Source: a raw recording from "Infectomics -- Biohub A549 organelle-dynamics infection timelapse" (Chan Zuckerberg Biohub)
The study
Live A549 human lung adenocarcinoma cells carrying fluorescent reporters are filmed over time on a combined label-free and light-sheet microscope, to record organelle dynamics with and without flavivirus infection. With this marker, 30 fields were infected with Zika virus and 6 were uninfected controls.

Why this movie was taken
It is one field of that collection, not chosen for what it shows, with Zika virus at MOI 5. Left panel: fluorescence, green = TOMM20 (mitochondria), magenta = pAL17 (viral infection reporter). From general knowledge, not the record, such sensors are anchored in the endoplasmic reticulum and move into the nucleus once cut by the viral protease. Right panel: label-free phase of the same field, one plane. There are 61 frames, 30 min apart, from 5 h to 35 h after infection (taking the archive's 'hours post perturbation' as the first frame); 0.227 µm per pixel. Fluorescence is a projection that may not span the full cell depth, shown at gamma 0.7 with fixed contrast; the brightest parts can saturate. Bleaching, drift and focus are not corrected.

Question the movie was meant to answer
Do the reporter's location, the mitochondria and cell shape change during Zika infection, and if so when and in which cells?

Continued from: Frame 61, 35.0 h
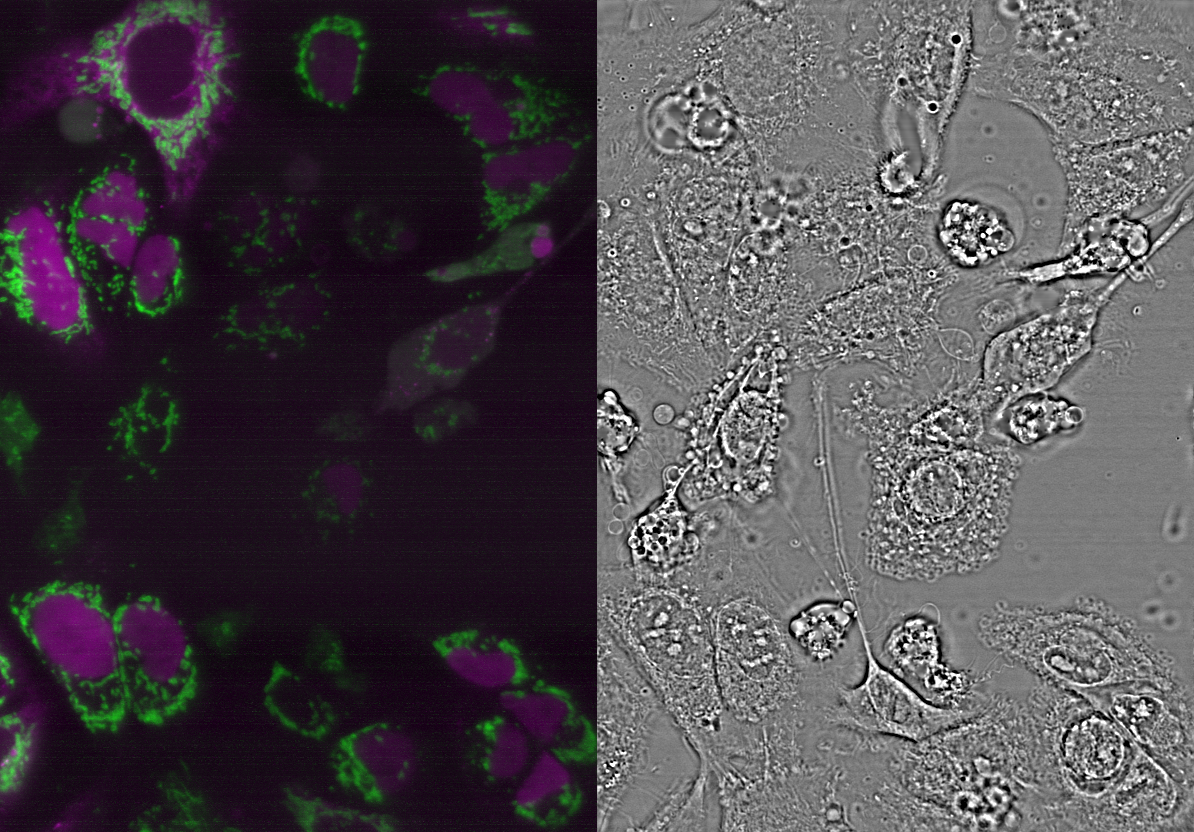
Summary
Zika's protease should cut the ER-anchored pAL17 reporter and release it into the nucleus, while TOMM20 outlines the mitochondria. From 5 to 8.5 h, A549 cells divided, migrated and kept mainly tubular mitochondria. Nuclear pAL17 was already present in many cells, as in uninfected fields, and daughter nuclei refilled after mitosis, so baseline signal was not proof of infection. From about 8–11.5 h, pAL17 rose in single nuclei. Puncta and overall reporter signal faded, but they also fade in uninfected fields. By 15.5–18 h more cells had shifted. One binucleate-looking body filled one nucleus from 10.5 h and the other only by 18 h, then separated, so it was almost certainly two cells. Apoptosis-like collapse began at 14 h and became widespread from 21.5 to 24.5 h, often with blebbing and sometimes after vacuolation. Mitochondria usually stayed distinct until collapse, when TOMM20 clumped, dimmed or turned diffuse. Divisions continued until at least 20.5 h, including one cell whose nucleus had already brightened. By 35 h corpses lay beside attached reporter-bright cells, two flat reporter-dim sisters and one large cell with a reporter-dark nucleus and long mitochondrial threads.

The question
Largely answered for timing, less so for cause. Reporter location changes asynchronously: compare the two apposed nuclei at 8.5 h, both rimmed, at 14–15.5 h, one filled, and at 18 h, both filled. Nucleus-like regions at least 1.5 times brighter than their surroundings rise from none at 5 h to about 20–34% from 18 h; they stay at or below 3% in three uninfected fields (one well, so not independent) and reach about 10–16% in a second infected well over the same period. In a control followed in phase, cells divide to near confluence without widespread blebbing death. The reporter shift and the death wave are therefore associated with infection. Shape changes most at death, starting in the large left cell at 14 h and spreading by 24.5 h. Mitochondria shorten in several cells, notably the upper-left daughters at 24.5 h, while control mitochondria stay long; but mitosis also fragments them, so a direct viral effect is not established. The shift preceded some deaths, yet TOMM20-only cells and a dim-nucleus cell also died. Without a direct viral label, neither cleavage nor viral killing is proven cell by cell.

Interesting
1. Nuclear pAL17 can fall and return. The lower-left cell lost about two-thirds of it in half an hour (26 h), partly regained it, dipped again (30–31 h) and recovered by 32.5 h, never dividing. A right-hand cell instead leaked it (33.5–35 h) while TOMM20 dimmed, probably dying. Envelope rupture with repair is plausible, as are damaged nuclear pores; confidence is moderate. Test with an independent NLS reporter, cGAS or BAF, and lamin imaging.

2. Fate seems to follow family. Both daughters of the cell that rounded at 5.5 h gained nuclear pAL17, vacuolated by 21 h and died at 23.5 and 24.5 h. Both daughters of its neighbour, dividing at the same time, faded and were still attached at 35 h. Mothers may pass on virus dose or antiviral state, but two families are anecdotal. Test by lineage tracking across fields, with NS3 or double-stranded RNA staining.

3. The large upper-left cell ends with a dark nucleus, cytoplasmic pAL17 and long mitochondrial threads. It may be uninfected, late-infected or restricting the virus. The pattern is clear, but its cause is uncertain. Test by staining the same cell for NS3 and double-stranded RNA, plus an interferon-response marker.

